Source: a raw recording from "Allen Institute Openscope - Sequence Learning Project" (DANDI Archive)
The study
Head-fixed mice on a running wheel passively watch three 2 s greyscale natural movie clips (A, B, C) while two-photon microscopy images four visual cortical areas at two depths each. It asks whether cortical neurons come to predict a learned A-B-C sequence, and whether this is common to several areas.

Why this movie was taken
It is one of many recordings, not chosen for its content, from a random-order session after three A-B-C training sessions. Mouse 688425 (female, 149 days, Cux2-CreERT2;Camk2a-tTA;Ai93) has GCaMP6f in upper-layer excitatory neurons, brighter when a cell fires. Single plane in V1, 275 µm deep, 3 min into the session. Left: fluorescence. Right: dF/F against each pixel's median in this clip, 0% black to +50% white; steady brightness is therefore removed. 142 frames, about 0.42 s apart, each averaging 4 raw frames, which blurs fast events; smoothed, motion-corrected by the authors, 1.16 µm pixels. Flickering speckle is noise. Onsets (s): A 0.8, 4.8, 18.8, 24.9, 28.9, 50.9, 52.9; B 2.8, 6.8, 32.9, 36.9, 38.9, 44.9, 46.9, 56.9; C -1.2, 12.8, 26.9, 30.9, 34.9, 42.9; grey 8.8, 10.8, 14.8, 16.8, 20.8, 22.8, 40.9, 48.9, 54.9, 58.9. Mean running per 3 s was 8-24 cm/s, then 2 in the last bin.

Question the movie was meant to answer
Which cells change in fluorescence, when, and does this relate to the clips, grey screen or running?

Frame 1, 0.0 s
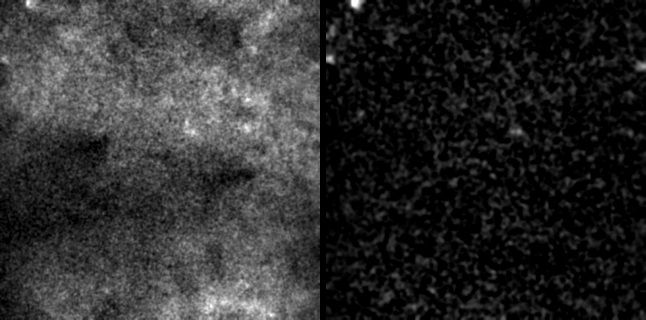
This is a sheet of visual cortex about 275 µm down, probably near the layer 2/3-layer 4 border, where excitatory neurons combine thalamic and local input with feedback and with signals about running. When one of these neurons fires, calcium enters through voltage-gated channels and binds GCaMP6f, which brightens within tens to hundreds of milliseconds and fades over several hundred as calcium is pumped out. Each transient therefore reports a recent burst of spikes rather than single ones. In mouse V1, upper-layer neurons typically fire sparsely, each preferring particular image features. The experiment asks whether learning A-B-C leaves these cells predicting what comes next, here tested with the clips in random order.

The mouse is running and is 1.2 s into clip C. Most of the population is near its baseline: the diffuse fluorescence, probably mostly neuropil, is cancelled in dF/F, and the broad dark bands are probably shadows of overlying vessels. One small site near the middle of the field is modestly above its median, probably a cell or process with raised calcium. Stronger spots sit at the top, left and right borders; they could be active cells, but motion correction is least reliable there. One frame cannot link any of them to clip C or running.

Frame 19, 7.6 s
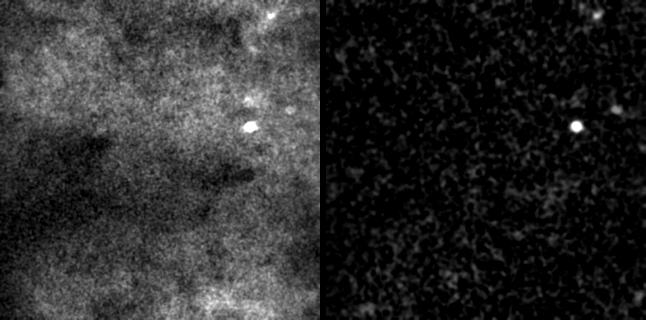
One excitatory neuron right of centre has just fired a strong burst. Its GCaMP6f is near baseline at 6.3 s, already raised at 6.7 s, and at the +50% ceiling from 7.1 to 7.6 s. The compact spot fits a cell body loaded with calcium by many spikes. A second cell near the upper right border also rises at 6.7 s, peaks at 7.1 s and is now fading, and a weaker site is raised beside the main cell, while most of the population stays quiet. That sparse pattern argues against a field-wide effect of running, which continues throughout.

Both rises begin by about 6.7 s, as A gives way to B at 6.8 s, so B alone cannot be assumed to have started them; late A or the switch could have. The main cell was near baseline 1.0 s into the first B, also preceded by A, so neither B nor the learned A-to-B order reliably drives it so far.

Earlier, an upper-right cell was raised from A's onset, reached the ceiling 0.9 s into that first A (1.7 s) and was gone by 2.9 s. A lower-left cell was also raised at 1.7 s. Neither burst strongly at the same point of the second A.

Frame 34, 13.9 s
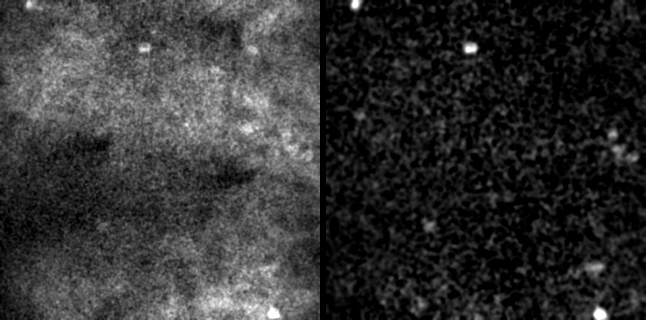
The neurons keep firing sparsely, with different cells taking turns. The strong burst cell had almost returned to baseline by 8.4 s, as expected for GCaMP6f once a burst ends. Activity did not stop when B gave way to grey. One upper cell was already bright at 8.8 s, at the switch itself, stayed bright to 10.5 s and faded by 10.9 s, so its firing probably began at the very end of B and carried on without a movie. A second, near the upper left corner, rose from weak at 9.3–9.7 s to strong at 10.5 s and was still raised at 12.2 s, suggesting prolonged or repeated firing. A lower-right cell fired briefly at 10.5 s. Grey has no moving features, so the last two could be spontaneous, running-related or delayed responses to B's end. By 12.6 s no cell stood out.

Now, 1.1 s into C, a different set is active: an upper cell close to, but not the same as, the one at 9.7 s, several weaker sites to the right and below, and two bright spots at the borders. Diffuse dF/F fell when grey began, crept up during the unchanging grey, and is higher again now, which fits visually driven neuropil better than screen light. One repeat cannot establish C selectivity.

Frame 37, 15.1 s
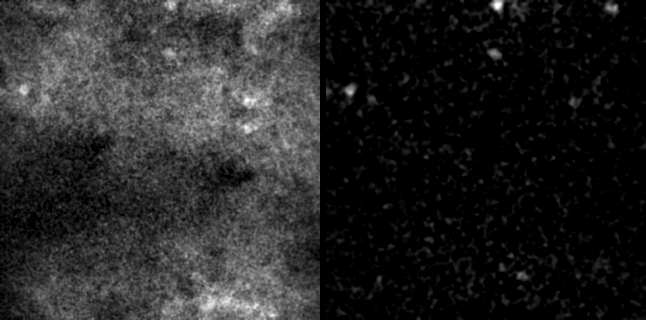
A small group of neighbouring sites near the left border, probably two or three neurons, fired late in clip C. One was clearly bright 1.5 s into C, when the border site was weaker; by 1.9 s both were very strong and a third beside them had joined. The tight grouping suggests shared input, though one site could be a process of a neighbouring cell. The upper cell active at 1.1 s was already fading at 1.5 s and gone by 1.9 s, so different cells fire at different moments of the clip, perhaps as its features change.

At 15.1 s, 0.3 s into grey, the left group has dropped sharply, consistent with its firing having stopped. A top-border site, already weakly raised in C's last frame, is stronger. An upper cell is newly raised at the place of the one that fired as B gave way to grey, and so is an upper-right corner site that was also raised 0.5 s into that earlier grey. These two sites may therefore respond when a clip ends. Diffuse signal falls across the field and more where the tissue is brighter, as expected if neuropil quietens when the movie stops; uniform screen-light leakage would lower it equally everywhere.

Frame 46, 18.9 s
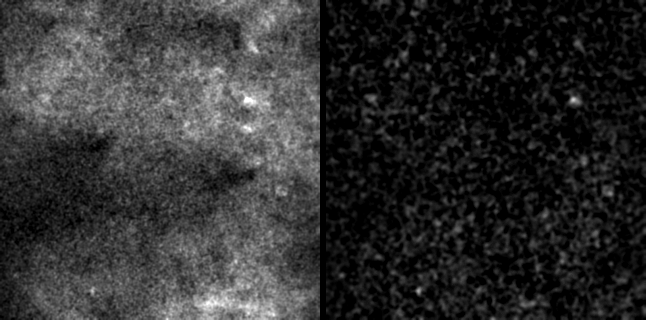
The neurons kept firing through the first half of this four-second grey period, then mostly fell silent. A cell in the upper right, faintly raised at 15.1 s, had fired a strong burst by 15.6 s, 0.8 s after C ended. It was still bright at 16.4 s, fading by 16.8 s and undetectable at 18.1 s, then rose modestly again at 18.5 s, before A began, so it fired again without a clip. A cell near the lower border peaked later, at 16.4 s, and several weaker sites appeared at 16.8 s, but by 17.7 s little remained. The earlier grey period also ended quietly, so the activity may be a delayed effect of the movie ending, though spontaneous firing fits too. Running continued throughout, so it alone does not explain the lull.

At 18.9 s, 0.1 s into A, diffuse signal rises across the field. It had already climbed slowly during the grey, when the screen was unchanging, and its rise over the first half second of A is larger in brighter tissue. Visually driven neuropil is therefore the better reading, although a small leak of screen light cannot be excluded. A faint ring-shaped cell toward the right, probably cytoplasmic GCaMP6f around an unlabelled nucleus, may be starting to respond, but one frame cannot establish this.

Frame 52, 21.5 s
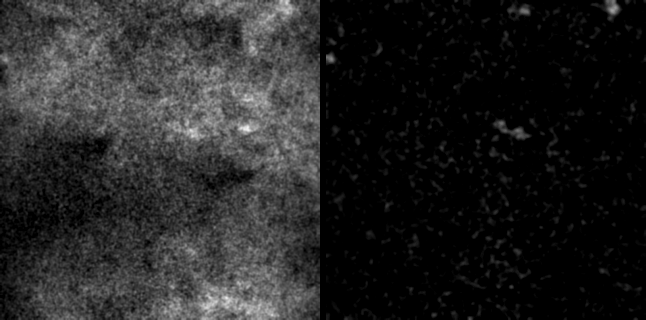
Different neurons again fired at different moments of one clip, with the clearest transients late in A. No cell stood out at 0.6 or 1.0 s, so the strong burst an upper-right cell fired 0.9 s into the first A was not repeated. The faint ring-shaped cell from 18.9 s did not develop a transient. At 1.4 s a lower cell was very bright; it was dimmer by 1.8 s and gone 0.2 s into grey, which suggests one short burst. Two left-border sites fired in turn, one at 1.4 s and another, about 40 µm away, at 1.8 s. The later one had also been weakly raised 1.7 s into the first A. An upper cell and a weaker upper-left site also appeared at 1.8 s; the upper cell was undetectable 0.4 s later.

In grey, an upper-right corner site appears by 0.2 s and is still raised at 21.5 s, joined by a top-border site and an elongated pair near the middle. The corner site lies where one rose 0.5 s and 0.3 s into the greys after B and C, so it has now followed all three clip-to-grey switches. A response to the movie ending is plausible, though it was also raised early in the first B.

Diffuse signal fell gradually, starting before A ended, as neuropil would if the clip's later features drive it less.

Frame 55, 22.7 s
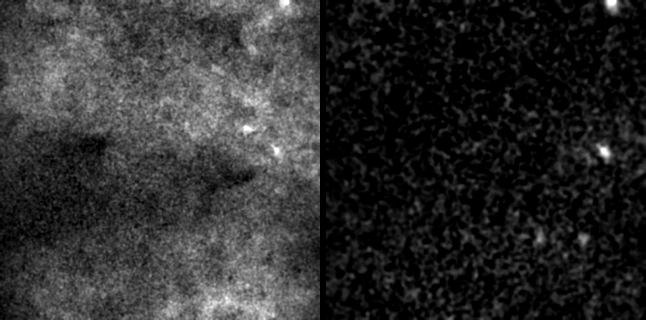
Firing nearly died away about 1.5 s into grey, then different neurons fired abruptly. The elongated pair near the middle resolved into two separate spots at 21.9 s, probably two neighbouring cells or a cell and a process. Both were faint by 22.3 s and are now gone, consistent with brief firing soon after A ended.

At 22.7 s, 1.9 s into grey, a compact site near the right edge is very bright after being undetectable 0.4 s earlier, probably a cell that has just fired a burst. Two weaker sites appear below it. A bright site at the top border lies about 10 µm above the corner site that followed the end of A, so it may be a neighbour rather than the same cell, and its late timing is not an offset response.

Diffuse signal also rises across the field, although the screen should still be grey. The rise is larger in brighter tissue and there is no matching shift of the field, so neuropil activity, perhaps linked to arousal or to recovery after the clip, fits better than screen-light leakage; a small focal shift remains possible.

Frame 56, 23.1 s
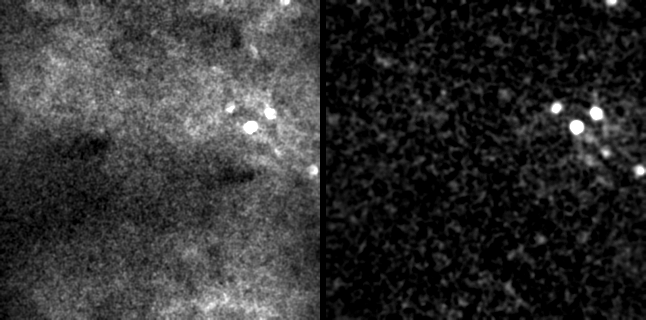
A local group of neurons has fired almost together while the screen stayed grey. Three compact sites in the upper right, undetectable in dF/F at 22.7 s, are now at or near the +50% ceiling, and a fourth has appeared at the right border. The brightest was already visible in raw fluorescence at 22.7 s, so it probably has high resting GCaMP6f and has now added a burst. It is the same neuron that burst as A gave way to B at 7.1–7.6 s, so that cell needs neither clip.

The earlier right-side cell has already faded sharply, and the two weaker sites below it are nearly gone, so firing has passed to other cells within one frame.

The 22.8 s grey onset only continues the grey, so a change of image cannot explain this. Shared local or recurrent input is a plausible cause; in mouse V1, similarly tuned upper-layer neurons connect preferentially. Running-related or spontaneous drive, or expectation of a clip at the 2 s boundary, is also possible, but one event cannot separate them.

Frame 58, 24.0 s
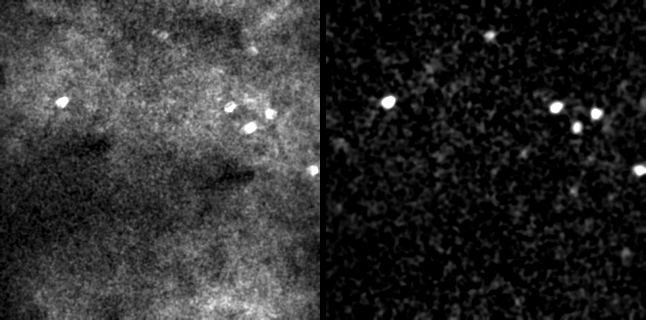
The local group in the upper right stays active during continued grey, but its members no longer change in step. The cell with high resting GCaMP6f is still very strong at 23.6 s and has clearly weakened by 24.0 s, so its firing has probably stopped or slowed. Its left-hand neighbour and the right-border site instead strengthen after 23.1 s and remain high, suggesting further spikes. The +50% ceiling hides peaks, so how long each cell fired is uncertain. Shared input may have started the group together, with each cell then firing for a different time.

Far across the field, an upper-left neuron goes from barely raised at 23.6 s to very bright at 24.0 s, fitting a new burst, while an upper site rises more weakly and the top-border site fades. Activity is therefore not confined to one cluster.

This is 3.2 s into grey, a phase that was nearly silent in the previous long grey period. Delayed response to clip offset now looks a weaker explanation than spontaneous, running-related or internally generated firing.

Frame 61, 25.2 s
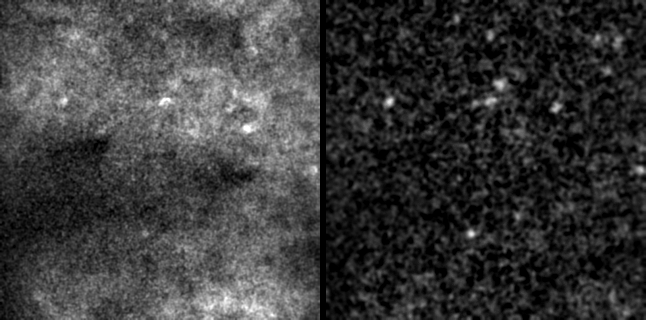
The burst that began during grey winds down unevenly, with some neurons firing again. The upper-left cell fades from 24.0 to 24.8 s, as expected for GCaMP6f after a burst. In the upper-right group, the right-hand member falls steadily. The cell with high resting GCaMP6f drops by 24.4 s, partly recovers at 24.8 s, then returns to baseline; its persistent raw brightness is mostly resting signal. That rebound while its neighbours faded suggests a second, smaller burst, probably independent of the group, still with no clip visible. An upper right-centre cell also rose briefly at 24.4 s, in grey.

At 25.2 s, 0.3 s into A, the upper-left cell is brighter again, and an elongated site near the upper middle, another just above it and a compact lower site are newly raised. These are candidates for early A responses, but the diffuse signal also jumps field-wide at A onset, as at 18.9 s, and may inflate weak rises. The jump is larger in brighter tissue, which fits visually driven neuropil better than a uniform leak of screen light.

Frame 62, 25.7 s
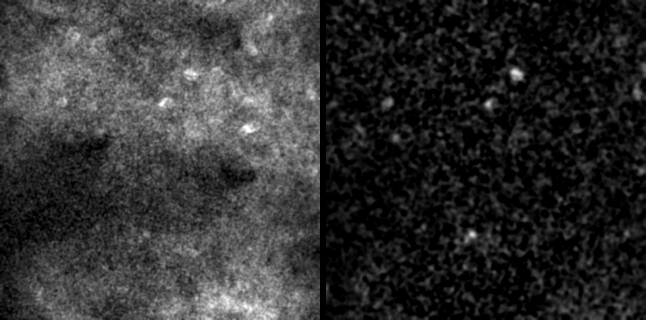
Firing has passed to another excitatory neuron as clip A continues. A cell in the upper right-centre, at most a faint ring at 25.2 s, is now compact and bright in both raw fluorescence and dF/F, 0.8 s into A. It has probably just fired a burst, filling its cytoplasm with calcium-bound GCaMP6f. The same cell had also risen at 24.4 s, in grey, and no cell stood out at 0.6 or 1.0 s into the previous A, so this is not a reliable response to that moment of the clip.

The site just above the elongated one is gone, as are the sites toward the upper right, consistent with brief firing. The elongated site has shrunk to a compact spot over a cell bright in raw fluorescence, so that neuron probably fired around A's onset. The upper-left and lower cells dim, so their firing has probably slowed or stopped.

Diffuse signal also falls while A is still playing, so the onset jump was not sustained. A neuropil response that is strongest early in the clip would do this.

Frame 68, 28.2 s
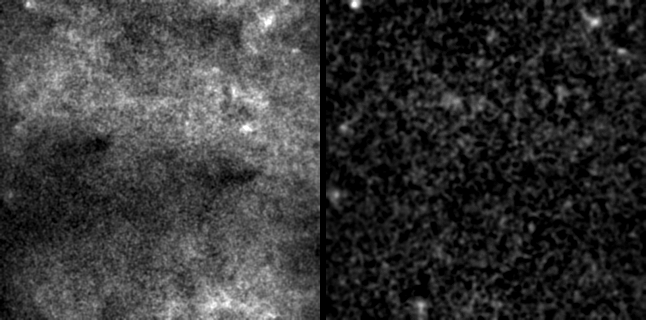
One excitatory neuron near the middle of the field fired at least two bursts during late A. It is very bright 1.2 s into the clip, dimmer at 26.5 s, then brightest at 26.9 s, as A gives way to C. It fades through 27.3 s and is nearly at baseline by 27.8 s, as GCaMP6f does once spiking stops. The second peak comes too close to the switch to be readily explained as a surprise response to C replacing the learned B; late A or spontaneous drive fits better.

The upper right-centre cell active at 25.7 s decayed as this neuron fired. A lower cell, weakly raised at 26.1 s, became bright 0.4 s into C, then faded. Its first rise falls 1.2 s into A, close to its strong burst 1.4 s into the previous A.

At 1.3 s into C, a top-border site that peaked at 27.8 s persists, and sites at the upper right, left border and lower border are newly raised. The top-border site has now been raised 0.9–1.3 s into all three showings of C seen so far, and the lower-border site in the last two. That makes both repeatable C-response candidates. The field is steady to within a micrometre, so edge motion is an unlikely cause.

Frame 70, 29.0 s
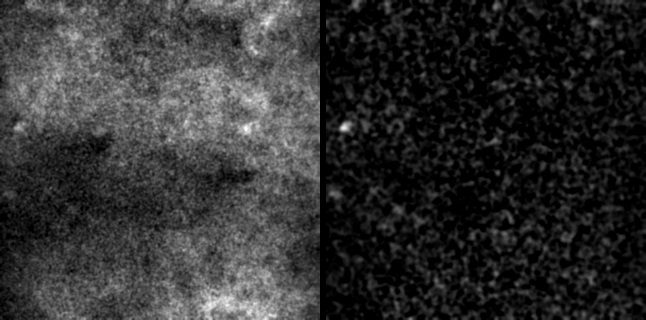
Near the left border, one excitatory neuron fires a strong burst as clip C gives way to A, while most other active cells fall quiet. It is weakly raised 1.3 and 1.7 s into C, then bright in both dF/F and raw fluorescence at 29.0 s. That is only 0.1 s into A, and the rise began during C, so late C is a likelier drive than A. The border site below it peaks earlier, at 28.6 s, and then fades.

A group near the left border also fired late in C at 14–15 s, but this neuron lies more than 30 µm from any of them and that group stays quiet now, so it is a different cell. Left-border neurons may tend to fire late in C, but no single one has yet repeated.

The top-border, lower-border and right-hand sites are gone by 28.6 s, and the upper-right site fades more slowly. Diffuse signal falls rather than jumping at this A onset. The earlier jumps followed grey, so A's onset alone does not produce them; the preceding image matters, as it would if neuropil responses adapt or decay from one clip to the next.

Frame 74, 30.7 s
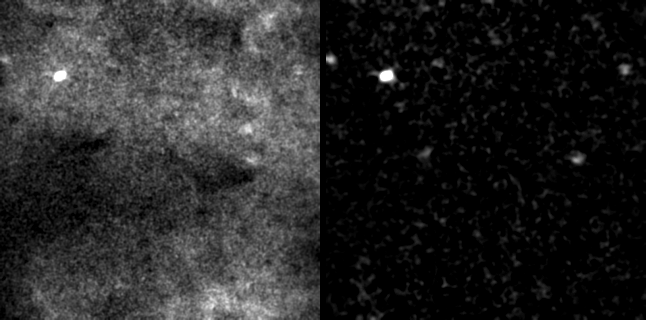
Activity passes from cell to cell through clip A, ending with the strongest burst of this interval. The left-border neuron fades within 0.5 s of A's onset and does not rise again, so A did not visibly sustain its firing. A lower-left cell is bright by 0.5 s and decays over the next second, as expected after one burst. The same site was raised 0.9 s into the first A, so it may respond to early A. At 1.4 s an upper cell and a ring-shaped cell near the right edge light up; the upper one is gone one frame later. The lower cell active around this time in two earlier As is only faintly raised.

By 30.7 s, 1.8 s into A, an upper-left neuron barely raised 0.4 s earlier exceeds the dF/F ceiling and is brilliant in raw fluorescence, so many spikes probably came close together. Weaker left-border and right-centre sites join it.

The left-border site is at the same place as one that was strong 1.8 s into the A at 18.8 s and weak 1.7 s into the first A, a repeatable late-A candidate, though it stayed near baseline late in two other As. The upper-left neuron shows no such match late in those As, so its selectivity remains doubtful.

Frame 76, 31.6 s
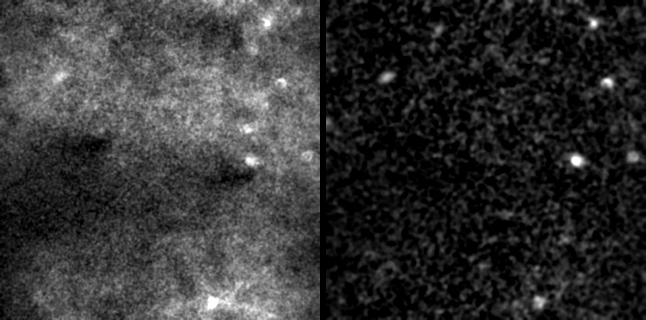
The right-centre neuron carries the strongest new burst across the switch from A to C. It was already weakly raised 1.8 s into A, exceeds the dF/F ceiling 0.2 s into C, and remains very bright at 31.6 s. Because its rise began before the switch, surprise at C replacing the learned B cannot explain its onset, though C could have added spikes.

The upper-left neuron is still brilliant at 31.1 s but has dropped sharply by 31.6 s, which fits one burst ending near the switch. The left-border site is already gone. Weak upper-middle and upper-right corner sites appear at 31.1 s and mostly fade, while an upper-right neighbour, at the place of one raised late in the previous C, sharpens into a bright spot.

By 0.7 s into C, a partly ring-shaped upper-right cell, a right-edge cell and a lower-border site are newly raised. The right-edge cell was also raised 0.7 s into the C at 12.8 s, so it already has one repeat; the others need repeats. Diffuse signal rises at this A-to-C switch, opposite to the fall from C to A, and most in bright tissue, as expected if C drives the neuropil more strongly than late A.

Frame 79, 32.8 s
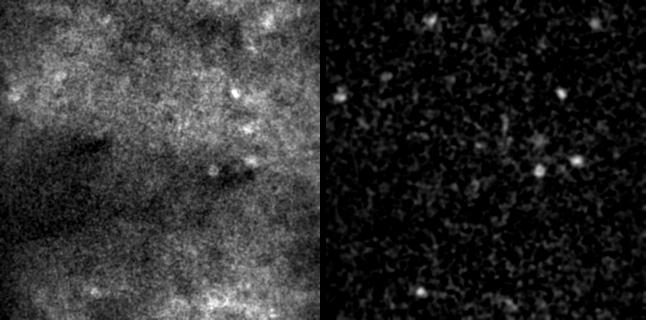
The right-centre neuron stays at the dF/F ceiling through 32.4 s, about 1.3 s in all, then fades sharply. GCaMP6f usually decays faster after one burst, so continued or repeated firing during C is likely. A neuron above it, undetectable 0.7 s into C, reaches the ceiling by 1.1 s, holds through 1.5 s and is fading by 1.9 s. This transient began and peaked well inside C, and the same site was faintly raised 1.3 s into the previous C, making this neuron a C-response candidate. A weaker upper cell, active 1.1–1.5 s into the C at 12.8 s, is raised again at the same phase.

Other cells fire more briefly. The right-edge cell and then the partly ring-shaped cell fade, and three weak lower sites appear only at 32.0 s. The upper-left neuron rises modestly again at 32.4 s, probably from further spikes.

Left-border activity returns 1.5–1.9 s into C, but at a different spot from either earlier late-C event, so it is probably another neuron and not a repeat. A right-centre ring-shaped cell and a lower-left cell newly light up at 32.8 s, just before B, so B cannot explain them. The lower-left cell also fired in grey at 16.4 s. Late C, spontaneous firing or anticipation could account for both.

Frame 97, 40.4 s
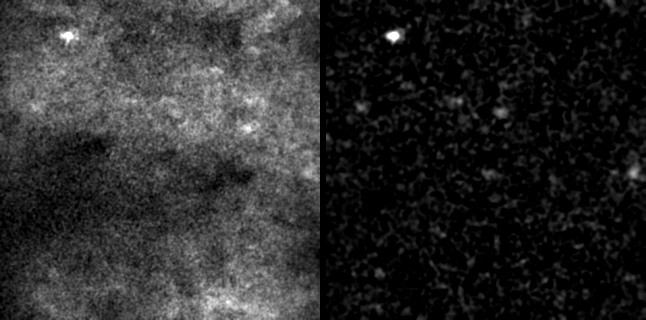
When clips repeat, some of the same excitatory neurons fire again at the same moment. In the first of the back-to-back Bs an upper-left cell is raised 0.9 s in and a neighbour about 9 µm away is faintly raised at 1.4 s. In the second B the first is strong at 1.0 s and the neighbour exceeds the ceiling at 1.5 s, so both the cells and their order repeat while burst size varies. The neighbour also rose 0.2 s into the second B, so its timing is not exact. The partly ring-shaped upper-right cell, active 0.7 s into the previous C, reaches the ceiling 0.8 s into this one (35.7 s), and a lower-border cell weak late in the previous C fires strongly at 1.7 s.

Other cells do not repeat. The neuron that peaked 1.1–1.5 s into the previous C stays silent. The right-centre ring-shaped neuron peaks 0.7 s into the first B and is weakly raised 0.9–1.4 s into the next, but its first rise preceded B and it is missing 1.5 s into the third.

The left-border neuron and an elongated upper cell are already very bright at 34.9 s, as B gives way to C, and fade after 0.4 s. C can hardly have started them; late B or spontaneous firing is likelier, and the late-C idea weakens.

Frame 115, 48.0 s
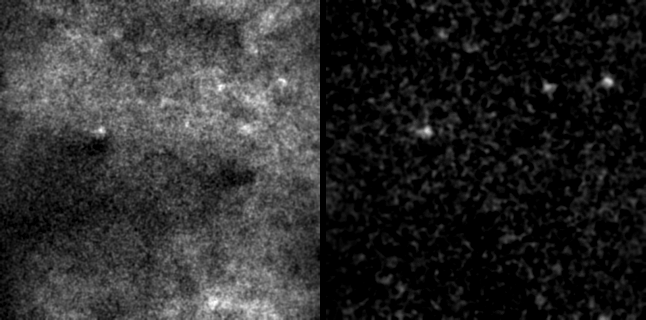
The population goes almost silent in grey, then firing resumes with the movie, partly in neurons seen before. The upper-left cell's strong late-B transient is gone 0.7 s into grey, and one other upper-left cell fires alone at 42.1 s. Running continues, so it alone does not sustain firing.

In C, an upper neuron is at the dF/F ceiling 0.8–1.3 s in and brilliant in raw fluorescence. It is the cell active 1.1–1.5 s into the Cs at 12.8 and 30.9 s, so it has now fired at this phase in three of the five Cs played in full. The partly ring-shaped upper-right cell is raised at 0.8 s, as in the two previous Cs. An upper-left cell fires strongly at 1.7 s, as it did late in the previous C.

Both the upper and the ring-shaped cell are quiet by 0.5 s into B, then burst again at 0.9 s (45.8 s), so neither is C-only; the clips may share a feature they prefer. At 1.4 s the late-B upper-left cell rises again, its third B at that phase. Now, 1.1 s into the repeated B, the ring-shaped cell is raised once more, with a site beside the left vessel shadow and another in the upper right. Diffuse signal is lowest early in grey and recovers before C starts, which fits neuropil better than screen-light leakage.

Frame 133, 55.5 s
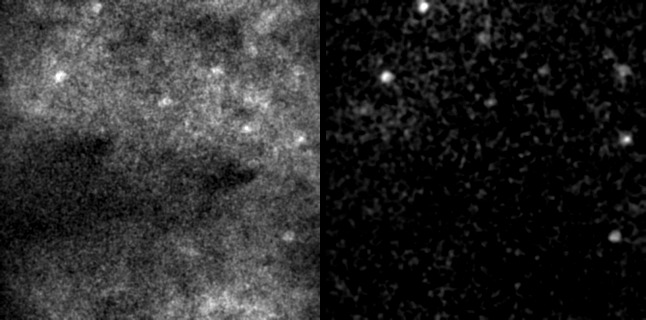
Back-to-back A clips again recruit an overlapping set of neurons. A neuron near the upper middle is bright 1.2–1.7 s into the first A, rises again by 0.5 s into the second and passes the dF/F ceiling at 1.4 s. It is the cell that fired early in the A at 24.9 s, so A drives it repeatedly, though at varying moments. A second neuron above and to its right joins at the ceiling only in the second A; it had fired before as B gave way to C at 34.9 s. Both leave only a trace 0.6 s into grey, consistent with GCaMP6f decay.

Late in the first A, two left-border sites fire in turn at 1.2 and 1.7 s, the same sites and order as in the A at 18.8 s. The upper-left neuron that burst 1.8 s into the A at 28.9 s is raised at 1.7 s. None of them repeats late in the second A, so responses to A are variable.

Grey again does not silence everyone: the lower-left cell that fired in grey at 16.4 s is bright 1.6 s into the earlier grey. Now the same upper-left late-A neuron is strong, with several right-hand sites and a top-border site. The upper-right corner site that followed earlier clip-to-grey switches stays quiet after both this A and the preceding B.

Diffuse signal now stays raised mainly in the upper field, unlike its collapse after B, which suggests regional neuropil activity, though slight focal shift could contribute.

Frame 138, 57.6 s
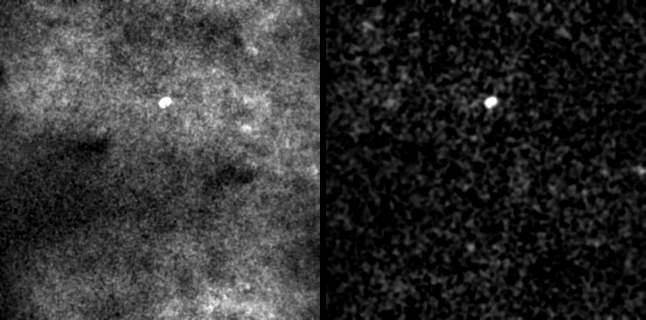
Firing dwindles through grey, then a single excitatory neuron bursts strongly during B. By 56.0 s the upper-left, top-border and lower-right sites have faded or gone, while a cell near the upper-right edge lights up and is nearly gone one frame later, so its burst was short and came with no clip on screen. A weaker upper-right cell stays raised for about 0.8 s.

A right-border site appears at 56.8 s, is still bright at 57.2 s and fades by 57.6 s. Its onset is too close to the 56.9 s switch to assign to grey, anticipation or B.

At 57.6 s, 0.7 s into B, an upper-middle neuron exceeds the dF/F ceiling after being undetectable one frame earlier. It lies where a trace remained at 55.5 s, so it is probably one of the pair that fired in A, which would argue against A-only tuning. The cell that burst at this phase of B at 7.6 s lay right of centre and shows no match. Running averages only 2 cm/s from about 57 s, so fast running is probably not needed for this burst.

